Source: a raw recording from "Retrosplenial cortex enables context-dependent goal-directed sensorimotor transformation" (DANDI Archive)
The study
Thirsty head-fixed mice learn to lick for water within 1 s of a 3 ms whisker deflection, but only in one of two alternating background noises; licking after a 10 ms tone is always rewarded. It asks how context changes the flow of cortical activity from sensation to movement.

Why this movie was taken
It is one of many widefield sessions, not chosen for its content, and may be uneventful. Awake female mouse RD049, left dorsal cortex through the cleared skull. GCaMP6f in layer 2/3 excitatory neurons (line inferred): brighter means more population calcium, but blood volume also alters brightness and is uncorrected. One dF/F panel, each pixel's 25th percentile subtracted, -1.7% (black) to +5.5% (white). Single cells are not resolved. Anterior right, lateral up, midline along the bottom; the top right corner is outside the brain and can flicker with movement. Approximate atlas positions (x, y %): whisker S1 (36,42), whisker S2 (34,26), tongue/jaw S1 (61,41), tongue/jaw M1 (74,52), anterolateral motor (80,66), whisker M1/M2 (70,81), retrosplenial (43,90). 200 frames, 0-29.85 s, 0.15 s each (15 raw frames averaged); pixels 27.8 µm. Brown noise (whisker not rewarded): whisker deflection 2.9 s, first lick ~3.4 s, no water; no-stimulus trials 11.9 and 25.6 s, no lick response. Other movements are not listed.

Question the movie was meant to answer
Does cortical brightness change around the whisker deflection, licking or no-stimulus trials, and if so where and when?

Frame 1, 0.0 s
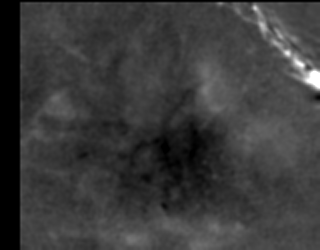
The layer 2/3 excitatory neurons of the left dorsal cortex form a linked sensory and motor sheet. When they spike, calcium enters and GCaMP6f brightens, rising within tens of milliseconds and decaying over hundreds, so each pixel sums cell bodies and neuropil. A whisker deflection normally reaches whisker S1 through brainstem and thalamus, then spreads to whisker S2 and whisker motor cortex. Licking engages tongue/jaw sensory and motor areas and anterolateral motor cortex. The trial at 2.9 s probes how far that sequence runs when brown noise signals that the whisker carries no reward, yet the mouse licks anyway.

Now, before any listed event, the cortex is in a low-activity state: most areas sit near their own 25th-percentile level, and whisker S1 and S2 show no distinct focus. Cortex medial and anterior to whisker S1, probably limb and trunk somatosensory cortex, lies below that level. Its neurons may be relatively silent, but the branching dark lines suggest vessels, so greater blood volume could be absorbing light there too. Tongue/jaw S1 and its lateral border are slightly elevated, as are a posterior patch, probably visual cortex, and patches along the midline. These probably reflect ongoing activity or small unlisted movements; one frame cannot tell. The bright rim at the brain's edge suggests slight movement, not firing.

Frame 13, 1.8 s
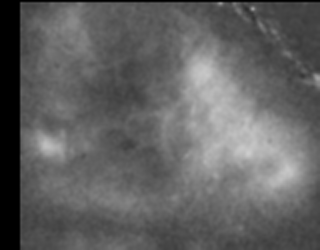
The cortex has moved from a quiet state into strong frontal and orofacial activity more than a second before the whisker deflection, so this is ongoing or self-generated activity, not a sensory response. The limb/trunk trough deepened along branching vessels by 0.3 s. It lifted partly within one sample, at 0.45 s, as lateral somatosensory neurons fired, but a remnant lingered over hindlimb cortex for about another second. Extra absorbing blood probably explains the branching, slow part of the trough, with a lull in firing perhaps adding to it.

The lateral somatosensory neurons stayed bright only to 0.6 s, while activity near tongue/jaw M1 persisted and spread anteriorly. A small focus, perhaps in forelimb or anterior whisker S1, appeared at 1.2 s and had faded by 1.8 s. Now a continuous band runs from the lateral edge of tongue/jaw S1 through tongue/jaw M1 to anterolateral motor cortex, with a separate posterior focus, probably visual cortex. Whisker S1 and S2 stay comparatively dim.

This pattern could accompany mouth, face or forelimb movement, or preparation to lick, but none is recorded here. Any later response must be judged against this raised baseline.

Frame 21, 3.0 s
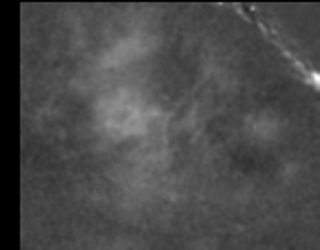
The frontal and orofacial neurons fell back to low activity before the whisker deflection, so the raised baseline I warned about had gone by then. The tongue/jaw-to-anterolateral band broke up mostly between 2.0 and 2.2 s, fast enough to reflect firing stopping and GCaMP6f decaying. Posterior, probably visual, neurons outlasted it, staying bright from 1.8 to 2.4 s before quietening by 2.9 s.

Around the deflection, activity moves to the whisker system. The 2.9 s sample shows a strip along the anterior border of whisker S1 and S2, a trunk/limb focus and a weak whisker motor focus. By 3.0 s whisker S1 holds a rounded focus, having risen from 0.9% at 2.7 s to 2.1%, and S2 a weaker one, where a deflection should act, while whisker motor cortex has faded. This is probably a sensory response, but it is weaker than the earlier spontaneous activity, and the 2.9 s strip may partly precede the stimulus.

Anterolateral motor cortex remains low, so no lick-related rise is evident there yet. The brighter brain edge hints at movement.

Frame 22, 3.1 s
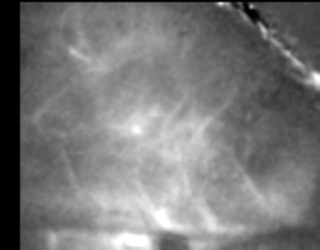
Within about a quarter second of the deflection, and before the first lick, signal rises across most of the medial and parietal cortex, but firing explains only part of it. The brightest features follow vessels converging on the midline and the edges of the midline sinus, while the lateral brain edge shows paired light and dark borders. GCaMP is in neurons, so these lines probably mean the mouse moved, shifting the brain or briefly emptying its veins so that less light is absorbed.

The diffuse rise between vessels is a better neuronal candidate. It includes limb/trunk cortex and a broad patch reaching from whisker motor cortex toward anterolateral motor cortex, which could be whisker input spreading forward, movement onset or both. Tongue/jaw M1 stays dim. The rounded whisker S1 focus is now overlain by a compact spot at its medial margin, perhaps a vessel junction, so its response cannot be measured cleanly here.

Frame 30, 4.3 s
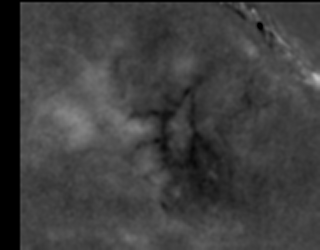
Around the first lick, activity concentrates in limb and trunk somatosensory cortex rather than in the tongue/jaw or anterolateral motor areas. The vessel-shaped brightening peaked at 3.3 s and had roughly halved by 3.6 s, though the sinus edges stayed bright to 3.9 s, while the limb/trunk neurons kept brightening into a broad patch. By 3.9 s it holds two foci, probably hindlimb medially and forelimb anterolaterally. This probably reflects touch and proprioceptive feedback from body movement with the lick, though that movement is unrecorded. Tongue/jaw S1 brightens only faintly, and the frontal rise largely fades by 3.6 s, so it was transient.

The limb patch collapses between 3.9 and 4.2 s, as firing stops and GCaMP6f decays, leaving weaker activity in probable visual cortex and around whisker S1. By 4.3 s dark branches cross recently active limb cortex, so dilated vessels may now absorb more light, exaggerating the fall.

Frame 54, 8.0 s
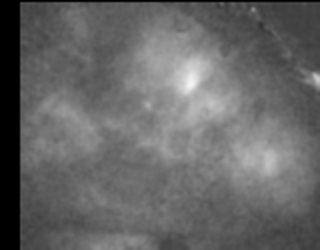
The limb/trunk trough is now best explained by functional hyperaemia: dilated vessels bring in absorbing blood about a second after the limb neurons fired. It deepens to 5.0 s along branching vessels, retreats by 5.7 s and is gone by 6.0 s, supporting my suspicion at 4.3 s that blood exaggerated the fall. Calcium-insensitive GFP recordings from the same dataset show such branching troughs too, after licking.

A run of orofacial bouts follows. At 5.1 s neurons between S2 and tongue/jaw S1 fire, with a weaker frontal patch, while the limb trough persists. By 5.6 s neurons at the anterolateral edge of tongue/jaw S1 and near tongue/jaw M1 brighten together, strengthen by 6.2 s and quieten by 6.8 s. Such co-activation fits reciprocally connected sensory and motor areas, probably during mouth or face movement. Bouts at 7.0 and 7.4 s again engage anterolateral motor cortex, but the sensory focus lies further posterior and lateral and probable visual cortex joins in, so different inputs are probably recruited. After a dip at 7.8 s, a compact lateral sensory focus, tongue/jaw M1 and anterolateral motor cortex surge together at 8.0 s.

The first bout begins 1.7 s after the first lick with no listed stimulus, so these are not clean whisker responses; later licks are possible but unlisted.

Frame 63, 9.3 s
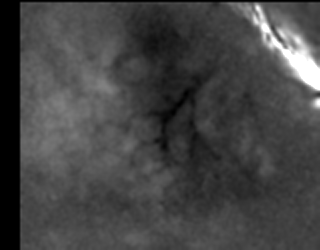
Limb and trunk somatosensory neurons fire strongly as the orofacial bout ends, probably because the mouse moves its body and touch and proprioceptive signals return. At 8.1 s vessel and midline-sinus edges brighten abruptly, again suggesting brain movement, while a limb focus appears. It broadens by 8.4 to 8.7 s, then fades from 8.9 s, its remaining activity shifting posteriorly, and is largely gone by 9.3 s.

Dark patches form by 8.7 to 9.0 s over the sensory focus and the anterolateral motor region active at 8.0 s. This spatial match and the delay fit functional hyperaemia, although inhibition could add to it. By 9.3 s the frontal patch has mostly recovered, and dark branches cross the limb cortex instead, as if blood follows the firing from place to place. Weak activity remains posteriorly, including probable visual cortex.

With no listed stimulus, this repeats the 3.1 to 4.3 s sequence, so that earlier limb patch probably reflected body movement generally, not whisker input or licking specifically.

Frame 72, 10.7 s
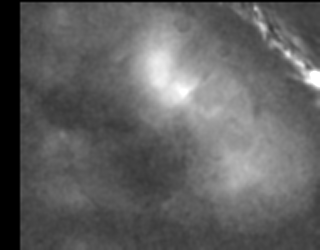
Another orofacial bout recruits sensory and frontal neurons together, after the limb cortex passes through another post-activity trough. Dark branches extend posteriorly by 9.6 s and the limb/trunk region is darkest at 9.8 s, just over a second after its neurons peaked. That lag matches the first episode and again fits functional hyperaemia. The tissue between vessels also darkens and rebounds by about 0.6% in single samples, near the fastest trough changes in calcium-insensitive GFP recordings from the same dataset. Blood could therefore account for the darkening, although a brief lull in firing may add to it.

At 10.2 s small limb clusters and a weak focus between S2 and tongue/jaw S1 brighten while frontal cortex is still dim. By 10.5 s a band joins that lateral focus to tongue/jaw M1 and anterolateral motor cortex. The sensory end then strengthens most, into two foci, probably through orofacial feedback added to sensory-motor coupling. No movement is recorded, and this precedes the no-stimulus trial at 11.9 s, so frontal activity there would not by itself indicate a trial response.

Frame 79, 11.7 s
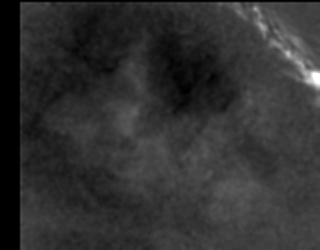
The orofacial bout grows into the strongest and broadest so far, then shuts off before the no-stimulus trial at 11.9 s. From 10.8 s the two sensory foci merge, and by 11.1 s neurons between whisker S2 and tongue/jaw S1 exceed the display range while tongue/jaw M1 and anterolateral motor cortex also peak. Recurrent excitation plus orofacial feedback probably drives this, though no movement is recorded.

By 11.4 s the lateral activity has collapsed, leaving a weaker medial patch in limb cortex and small foci near whisker S1 and probable visual cortex. Limb activity outlasting an orofacial bout resembles the sequence at 8.0 to 8.4 s, so face and body movements may be linked. It too is mostly gone by 11.7 s.

A trough deepens from 11.6 s over part of the recently active sensory cortex, with dark lines where vessel-like streaks were bright at 10.9 s. This fits functional hyperaemia added to reduced firing; its recovery could mimic activity after 11.9 s.

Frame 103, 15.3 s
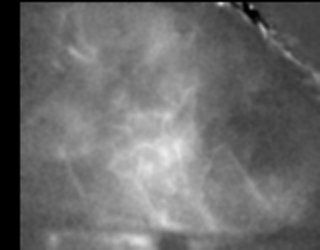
Orofacial sensory and motor neurons fire in repeated bouts across the no-stimulus trial, with limb activity often following. Frontal signal already rises in the sample spanning trial onset, and by 12.3 s, 0.4 s after onset, a band again joins tongue/jaw S1 to M1 and anterolateral motor cortex. Similar bouts preceded the trial, so this is probably self-generated, not evoked. The adjoining sensory trough is deepest about 1 s after that tissue peaked, fitting functional hyperaemia.

By 12.9 s limb neurons brighten and the band has faded, except for a frontal focus. It rebuilds by 13.5 s with posterior, probably visual, activity. At 13.8 s a compact focus fires in whisker S1, reaching 4.9%, about twice the focus after the 2.9 s deflection, and largely fades by 14.1 s. No deflection is listed, so whisking or self-touch probably drove it. The orofacial-frontal band stays strong to 14.1 s, but is a dark trough by 14.6 s: firing stopped, and blood drawn by the earlier bout probably deepens it. Activity remains near the border of whisker S1 and limb cortex.

At 15.3 s limb cortex brightens strongly, but vessels and the midline sinus light up and the brain edge shifts. As at 3.1 and 8.1 s, the mouse probably moved, so only the diffuse limb rise is a good candidate for firing.

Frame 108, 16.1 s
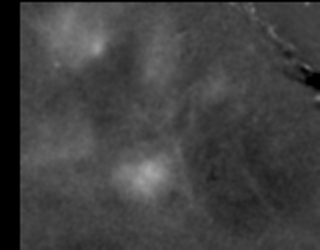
Limb and trunk somatosensory neurons fire through and beyond the probable movement, then fall silent unevenly, with the hindlimb/trunk region last. By 15.5 s most vessel streaks have faded while the diffuse limb signal strengthens into two foci, probably forelimb anterolaterally and hindlimb medially. This confirms that firing contributed to the 15.3 s rise. Touch and proprioceptive feedback probably drives it, as at 3.9 s. Tongue/jaw M1 stays dim, so limb activity does not need a simultaneous orofacial bout.

From 15.6 s the forelimb focus and surrounding tissue dim, and by 16.1 s only a compact medial focus remains. It holds its brightness from 15.9 s while its surroundings fade, so hindlimb or trunk neurons probably keep firing there rather than leaving only decaying GCaMP6f signal. Neurons posterior and lateral to whisker S2, perhaps auditory cortex, also brighten from 15.9 s, possibly from self-made sound. Whisker S1 is quiet by 16.1 s. A clear branching trough has not formed, but only 0.6 s have passed since the limb peak, so hyperaemia may still follow.

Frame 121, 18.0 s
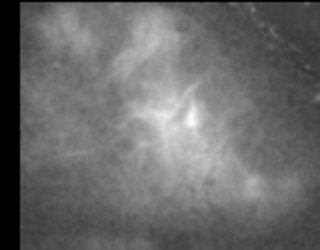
The cortex switches from local limb firing to broad activation, its strongest focus jumping between body representations. The hindlimb focus fades by 16.6 s without the branching trough I expected, so hyperaemia does not visibly follow every limb bout. At 16.8 s neurons between whisker S2 and tongue/jaw S1 fire strongly, near the top of the display range, with a weaker frontal rise; this is another orofacial bout. As that focus fades, a compact focus fires in whisker S1 at 17.3 to 17.4 s, about twice as bright as after the 2.9 s deflection, yet it has vanished by 17.7 s, when probable visual and auditory cortex dominate. That speed fits GCaMP6f decay better than blood change. With no listed deflection, whisking or self-touch probably drove it, so a whisker S1 focus is not proof of the stimulus.

By 18.0 s neurons around the forelimb and tongue/jaw S1 border fire strongly, with a lateral band and a weaker frontal focus. Vessels stay bright from 16.6 s, longer than in earlier probable movements. Reduced blood volume, perhaps arousal-related vasoconstriction, or a sustained brain shift may therefore inflate the diffuse rise.

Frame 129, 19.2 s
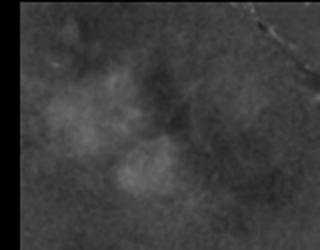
The broad activation breaks into separate sensory and motor foci, then shuts down across most of the cortex. Neurons at the forelimb and tongue/jaw S1 border weaken from 18.1 s and their spot is already dim by 18.5 s, while activity surrounds it: whisker S1, lateral tongue/jaw S1 and a region near tongue/jaw M1. By 18.8 s posterior whisker S1 is strongest, again without a listed deflection, so whisking or touch during face movement is plausible. The dark brain edge at 18.5 to 18.8 s suggests movement too.

Orofacial sensory and motor signals collapse together by 19.1 s, consistent with firing stopping and GCaMP6f decaying. At 19.2 s weak activity remains posterior to whisker S1 and in limb/trunk cortex. The trough is deepest where the forelimb-border focus and lateral band fired about 1.2 s earlier, with a sharp, possibly vascular medial edge, as hyperaemia predicts. The vessel brightening has largely gone, so some of the wider fall is probably vascular or positional rather than lost firing.

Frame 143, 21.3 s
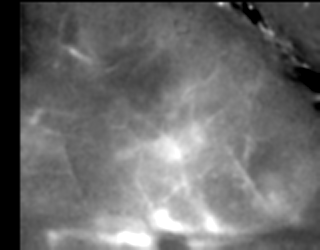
Sensory and frontal neurons fire together again, then activity contracts toward limb cortex as the mouse probably moves. By 19.5 s tissue near tongue/jaw M1 brightens with lateral somatosensory and medial cortex. The frontal part is gone by 20.0 s, while sensory activity forms a ring from whisker S1 to tongue/jaw S1. Its dim centre roughly overlies the 19.2 s trough, so lingering blood may mask firing there.

By 20.3 s the ring leaves a strip near whisker S2 and a strong limb focus. The cortex between tongue/jaw M1 and anterolateral motor cortex is now a dark patch, 0.8 s after its activity, a delay compatible with functional hyperaemia. By 21.0 s the former ring has only returned to baseline, with its centre slightly below, so firing that stops explains most of that change.

From 21.2 to 21.3 s vessels and the midline sinus flare and the brain edge shifts, as at 3.1 and 15.3 s. Limb cortex was active beforehand, so firing probably contributes to its bright focus, but vessels inflate it. The lateral trough persists despite the wider brightening.

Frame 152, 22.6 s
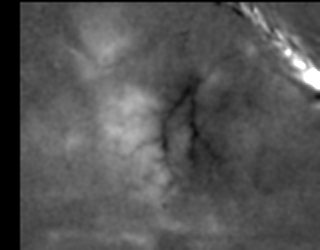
Limb and trunk somatosensory neurons keep firing after the probable movement, and activity then shifts posterolaterally toward whisker S1. Vessel and sinus brightening halves by 21.9 s while the diffuse limb signal broadens, so firing contributed substantially to the 21.3 s focus. By 22.2 s one arm reaches whisker S1, another the forelimb and tongue/jaw S1 border, and a separate focus lies posterior and lateral to S2, perhaps auditory cortex. The anterior arm then fades, leaving whisker S1 and adjoining trunk cortex active at 22.5 s and weaker at 22.6 s. Whisking or self-touch may drive this; no deflection is listed. Frontal areas stay dim, so sensory feedback is likelier than a new orofacial bout.

At 22.6 s dark branches cross the forelimb border, about 1.3 s after its neurons peaked, again fitting functional hyperaemia. They first appear at 22.5 s and sharpen within one sample while the brain edge, bright since 22.0 s, barely changes, so incoming blood is likelier than a new displacement.

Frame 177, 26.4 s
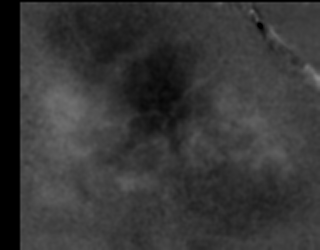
The limb bout's blood response arrives, then posterior, lateral sensory and frontal neurons fire together and quieten across the no-stimulus trial at 25.6 s. By 23.0 s limb cortex falls below the display range along branching vessels, 1 to 2 s after its neurons were strongly active. This is the longest-lasting trough yet: it contracts by 23.9 s but stays below range to 24.2 s, then lifts by 24.5 s. The brain edge stays bright throughout, so hyperaemia explains it best, though the wider dimming also suggests a cortex-wide lull. At 23.7 s neurons between S2 and tongue/jaw S1 fire briefly beside the trough, with a small frontal focus, so neighbouring circuits were not silent for long.

From 24.5 s probable visual cortex and a frontal patch, between tongue/jaw M1 and whisker motor cortex, brighten. By 25.2 s a strong focus joins them between S2 and tongue/jaw S1, probably during spontaneous facial movement, and before the trial.

By 25.8 s that focus and the frontal patch have dimmed, leaving activity in lateral tongue/jaw S1. At 26.4 s the sensory trough overlies the former focus about 1.2 s later, probably hyperaemia again, with no evident trial-evoked rise.

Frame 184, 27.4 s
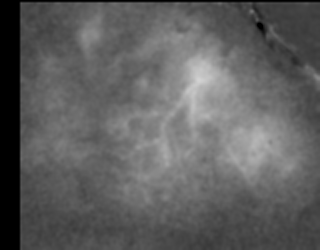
The cortex leaves its lull through spontaneous activity that starts in the whisker areas and then engages orofacial circuits. At 26.7 s neurons in whisker S1 and near S2 brighten together, more clearly than after the 2.9 s deflection, although no whisker stimulus was given. Whisking or self-touch probably drove them, about a second after no-stimulus trial onset.

By 27.0 s those foci have weakened, and cortex between S2 and tongue/jaw S1 fires with anterolateral motor cortex. Both quieten by 27.2 s as limb cortex rises, then tongue/jaw S1 and the tongue/jaw M1-anterolateral region strengthen by 27.4 s. This alternation suggests linked face and body movements, none recorded.

The earlier trough shrinks to a dim core between whisker S1 and tongue/jaw S1, probably lingering blood that masks firing. Vessels brighten while the brain edge stays steady, so reduced blood volume is likelier here than displacement and may inflate the diffuse rise.

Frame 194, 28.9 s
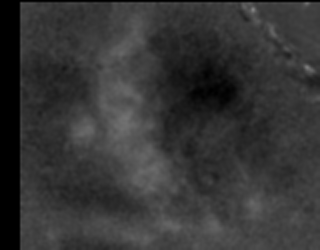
The orofacial bout hands over to strong limb and trunk firing as the mouse probably moves again, then activity shuts down over sensory and frontal cortex. By 27.8 s the limb neurons overtake the tongue/jaw S1 and frontal foci, which have weakened only a little, and a focus posterior and lateral to S2, perhaps auditory cortex, brightens. At 27.9 s vessels and the midline sinus flare and the brain edge brightens, so the limb patch, now above the display range, is inflated. Its diffuse signal outlasts the flare at 28.2 s, with a bright spot at the medial border of whisker S1, which supports real firing from body feedback. Most of this has collapsed by 28.5 s, consistent with GCaMP6f decay.

By 28.9 s a deep trough covers tongue/jaw S1 and its surroundings, about 1.5 s after orofacial neurons fired there, again fitting functional hyperaemia. It deepens over two samples and the brain edge shifts at the second, so displacement or a firing lull may add to it. A weak band persists from near S2 through whisker S1 to limb cortex, with a posterior, probably visual, focus.

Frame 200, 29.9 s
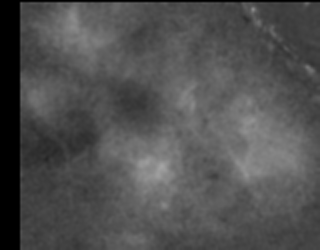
The cortex ends the movie with another spontaneous sensory-motor bout, this time resolving its spread. After the weak band fades, two compact groups of neurons brighten together at 29.3 s: one between whisker S2 and tongue/jaw S1, the other frontal, medial to tongue/jaw M1. Neither clearly leads at this sampling. By 29.6 s the sensory focus surges; by 29.7 s activity bridges tongue/jaw S1 and spreads into anterolateral motor cortex. Recurrent excitation between coupled areas probably drives this, perhaps with facial movement. The brain edge stays fairly steady, so displacement is unlikely.

By 29.9 s the sensory focus has collapsed, while anterolateral motor activity persists and limb and probable auditory and visual neurons brighten. A patch at the anterior margin of whisker S1 and the earlier posterior focus sit only at or just below baseline amid brighter cortex, so a weak blood response there is possible but not established.

The deflection was followed by a modest whisker S1 rise, but unprompted bouts like this exceed it, and neither no-stimulus trial gave a separable response.

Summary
Layer 2/3 excitatory neurons in linked sensory and motor areas fire in bouts lasting under a second or so, and the mouse's own movements probably drive many of them. Frontal and orofacial areas were active at 1.8 s, before any stimulus, then quietened. After the 2.9 s deflection, whisker S1 brightened modestly (2.1% at 3.0 s). A probable movement followed from 3.1 s, and limb/trunk cortex dominated around and after the lick (to 3.9 s). From 5.1 s to the end, co-activation of lateral sensory cortex with frontal and orofacial motor cortex recurred (5.1, 6.2, 7.4, 8.0, 11.1, 12.3, 13.7-14.1, 16.8, 23.7, 25.2, 27.0-27.4, 29.7 s). Limb/trunk firing often came next (8.3, 12.9, 15.3, 27.9 s). At 3.1, 8.1, 15.3, 21.2 and 27.9 s, vessels and sinus edges flared, so brain displacement or reduced blood volume inflated the neuronal signal; GFP control recordings from this dataset show similar flares around licks. Dark troughs commonly followed strong firing by about 1-2 s, probably because incoming blood absorbed light.

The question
Partly answered. After the deflection, a rounded focus appeared in whisker S1 and a weaker one in S2 (3.0 s), but related activity was already present in the 2.9 s sample and vessel artefact overlay it by 3.1 s. Around the lick, the clearest rise was in limb/trunk cortex (3.3-3.9 s), with only faint tongue/jaw S1 brightening and a transient frontal rise. Neither no-stimulus trial gave a separable response: the 12.3 s band and the 26.7 s whisker foci resemble activity seen without any trial. Spontaneous whisker S1 events reached about twice the evoked focus (13.8, 17.3 s). One trial, in one context and without movement records, cannot show what the noise context changes.

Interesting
1. Local troughs follow firing by about 1-2 s, often along branching vessels (5.0, 9.8, 23.3 s), though not after the 16.1 s hindlimb focus. GFP recordings, which cannot report calcium, show branching troughs after licking too, so blood is a likely cause. Limb troughs also follow probable movements, so they could be movement-locked; those over orofacial cortex (12.0, 26.3 s) arise without a vessel flare and better suggest region-specific hyperaemia. I am fairly confident of the lag and the vascular part, less that local firing drew the blood. Interleaved 405 nm or green-reflectance imaging would test it.

2. Orofacial bouts often hand over to limb/trunk activity (8.0-8.4, 12.3-12.9, 27.4-27.9 s): limb signal correlates best with orofacial signal 0.15-0.5 s earlier, more asymmetrically than when the traces are shifted at random. Face and body movements may be chained; such fidgeting drives much spontaneous neural and blood signal in awake mice (PMC8802326). Confidence is moderate for the sequence and low for its cause, since several limb peaks coincide with vessel flares. Face and body video with lagged regression could test it.

3. Whisker S1 fired strongly with no listed deflection (13.8, 17.3, 26.7 s). Whisking or self-touch is a plausible source, so spontaneous input may mask or alter the evoked response. Confidence is moderate that neurons fired and low for the source. Whisker tracking, whisker trimming and sorting trials by prestimulus activity would help.

